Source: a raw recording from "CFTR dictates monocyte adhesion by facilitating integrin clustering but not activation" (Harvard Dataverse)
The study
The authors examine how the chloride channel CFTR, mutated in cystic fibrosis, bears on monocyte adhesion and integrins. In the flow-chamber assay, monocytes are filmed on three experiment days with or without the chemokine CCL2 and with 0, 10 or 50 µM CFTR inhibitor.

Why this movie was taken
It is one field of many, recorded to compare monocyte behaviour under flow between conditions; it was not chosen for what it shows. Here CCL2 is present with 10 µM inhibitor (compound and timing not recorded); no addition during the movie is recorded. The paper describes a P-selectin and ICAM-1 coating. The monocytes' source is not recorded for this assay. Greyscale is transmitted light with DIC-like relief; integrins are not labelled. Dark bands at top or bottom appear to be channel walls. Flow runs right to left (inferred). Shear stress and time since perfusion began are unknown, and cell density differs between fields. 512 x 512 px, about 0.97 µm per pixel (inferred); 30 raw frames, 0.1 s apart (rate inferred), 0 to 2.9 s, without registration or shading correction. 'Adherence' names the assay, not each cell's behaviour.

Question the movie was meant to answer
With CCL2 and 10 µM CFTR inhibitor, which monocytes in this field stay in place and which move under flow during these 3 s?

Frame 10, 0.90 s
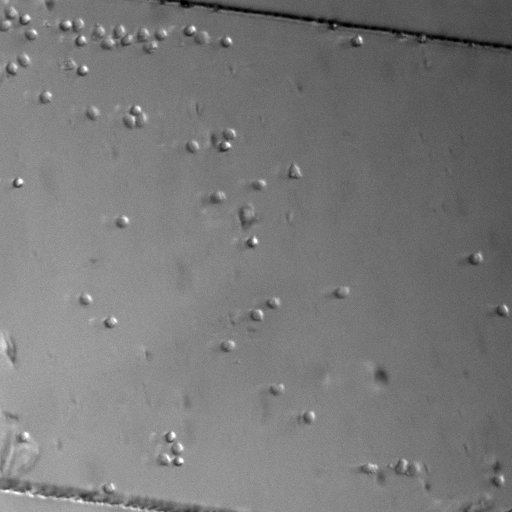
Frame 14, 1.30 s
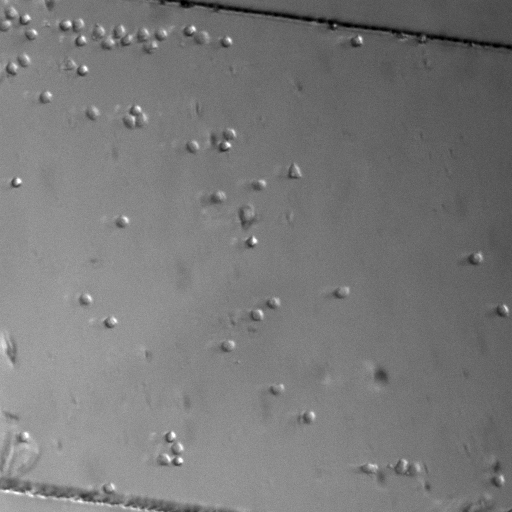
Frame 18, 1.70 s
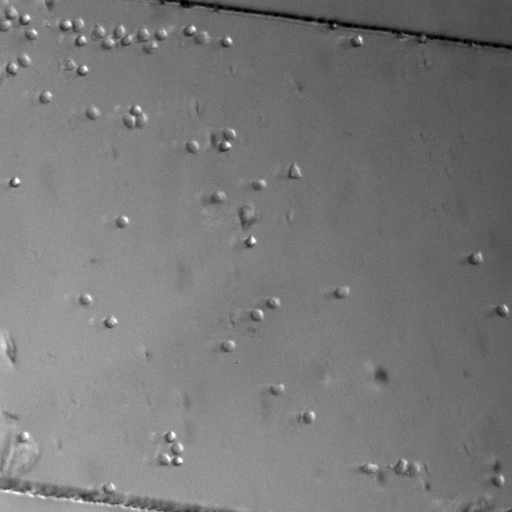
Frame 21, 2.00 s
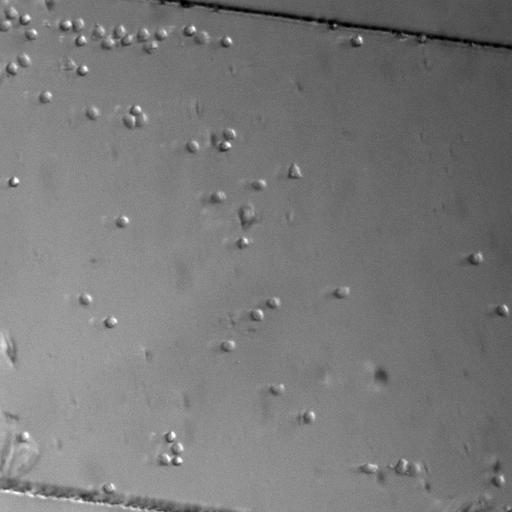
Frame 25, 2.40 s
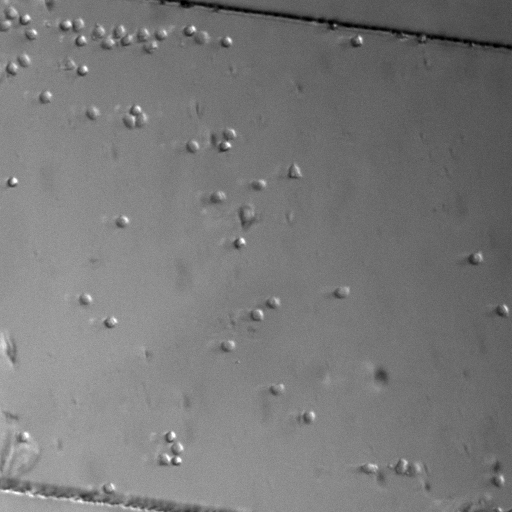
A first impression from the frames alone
Creep speeds up before a forward slip of about half a cell diameter, and the cell is caught again at once. The frames show this monocyte creeping below 3 µm/s, quickening to about 5 µm/s by 1.9 s, then moving about 6 µm within one 0.1 s interval. It stays near the floor while free bodies pass at millimetres per second, and nearby monocytes do not move. In neutrophils on P-selectin, the break of one membrane tether gives such microjumps. The quickening beforehand is the less expected part. It may be a tether stretching, or bonds failing one after another so that the load on the rest rises (inference). The link to CFTR is unknown.

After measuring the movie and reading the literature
Creeping monocyte slips, re-catches; early warning unproven
A white blood cell creeping along a sticky surface under flow lurched forward about half its width within a tenth of a second and was held again, probably because one of its attachments let go; it had quickened just before, but it had quickened as much earlier without slipping.

The decisive tests for cause, a membrane dye, integrin block and 500-1000 frames/s, cannot be run on these movies. The test that the 'warning' reading needs, whether quickening predicts slipping, came out against it or undecided.

What is seen. A monocyte creeping at about 2.7 µm/s moved about 6.4 µm between frames 20 and 21. Sixty-one held cells did not shift. A faint ghost of the old position in frame 21 places the move inside one exposure. The cell then crept at 5-11 µm/s for about 0.7 s before slowing to 2-4 µm/s, so it was caught, but not at its old speed.

The quickening before the slip is real: 1.7 and 2.1 times the earlier median, stable over nine tracker settings, without blending in frame 20. But the same cell was as fast at 0.4-0.6 s and then nearly stopped. The pair ranks 2 of 18. Across 466 creepers, 829 similar windows were followed by 2 slips, against 9 in 9,467 overall.

Six movies gave 14 slips in 13 of 466 creepers, in 5 of 6 movies, including ones without CCL2 and without inhibitor. The number ranges from 9 to 24 with the tracking filter, so no rates are compared. Slowing was seen after 13 of 14.

Could the imaging make a precursor? Partly. I injected instantaneous slips into real tracks: exposure blending alone raised the last step above 2 times baseline in 13 of 46. Real events exceeded 2 times in 10 of 11, median 3.0. That goes against pure blending and against my reading of simple chance. Yet lesser bursts show the same raised steps on both sides (72 bursts), and the step two before a slip is not consistently raised (p = 0.12). Slips thus look like peaks of ordinary speed bursts rather than events with their own warning. Events were chosen as speed peaks, which favours this shape. The 3 s excerpt cuts off several aftermaths.

Untested: what lets go. A membrane tether or a bond cluster would look alike here; any role of CFTR is untested. The nearest opened work, PMC4928115, shows labelled neutrophils on P-selectin jumping when a tether breaks; PMC8230032 reviews jumps of about 2 µm and load rebalancing; PMC3656870 shows load-sharing tethers in THP-1 cells. New here is only a monocyte example and its before-and-after speeds. The source paper could not be opened; its abstract does not report this.

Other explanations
(1) Progressive failure or tether stretching before the slip (first reader): about 30%. For: last-step excess over injected control; all 6 events with contrast above 0.93, this cell included, at 2.1-5.6 times. Against: penultimate step not consistent (0.7-2.9 times); 72 lesser bursts (1-2.5 px) show the same flanks (last step 2.6, following step 2.9 times baseline; above 2 in 69%), so the rise is not special to slips.
(2) Exposure blending as a false precursor: explains part. In injected instantaneous slips the last step had median 1.2 times and exceeded 2 times in 28%; 1.9 times when the slip fell late in the exposure. Rejected for this cell's frame 20.
(3) Flow pulse or stage jolt: under 5%. Held cells still, the other fast creeper did not jump (-0.34 px). Two slow creepers moved slightly more at that step (-0.22, -0.10 px), so a small fluctuation is not wholly excluded.
(4) Collision with a free cell: under 5%, none seen in the frames; a fast body between frames could be missed.
(5) CFTR or CCL2 effect: not tested; slips also occur without either.

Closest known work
Nearest: PMC4928115 (opened in passages). Labelled mouse neutrophils on P-selectin at 10 dyn/cm²; tether break is followed by a displacement 1.7 times that of the next frame (n = 22); several breaks within about 0.5 s give a very large jump. Same: sudden forward step, with load passing on. Different: tether seen, shear known, neutrophils; no pre-jump speed in the passages read.
PMC8230032 (opened in passages): review; anchor-point break gives a jump of about 2 µm, load is rebalanced on other tethers, viscous extension. The slip here is about three times larger.
PMC3656870 (opened in passages): THP-1 monocytic cells, AFM, CCL2 (MCP-1), load-sharing viscous tethers on VCAM-1; no flow slip.
PMC4474963 (abstract only). PMC8280113 (term search, no match).
Left as new: unlabelled monocytes on (as described) P-selectin/ICAM-1, and event-aligned speeds before and after a slip.

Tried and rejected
Drift, duplicated frames: rejected. First all-cell tracker gave no output; replaced. Tracker window/blur as cause of the quickening: rejected. Ghost in frame 20: rejected. Common flow fluctuation: population median step stays within about 10% in the two largest fields. Injected slips: 46 of 59 recovered, so some real slips are missed; the simulation assumes full-duty exposure and slips of 3-8 px. Condition comparison of slip rate not attempted: the filter changes NA field 2 from 4 to 15 events, and densities differ. Could not be run: high frame rate, tether dye, integrin block.

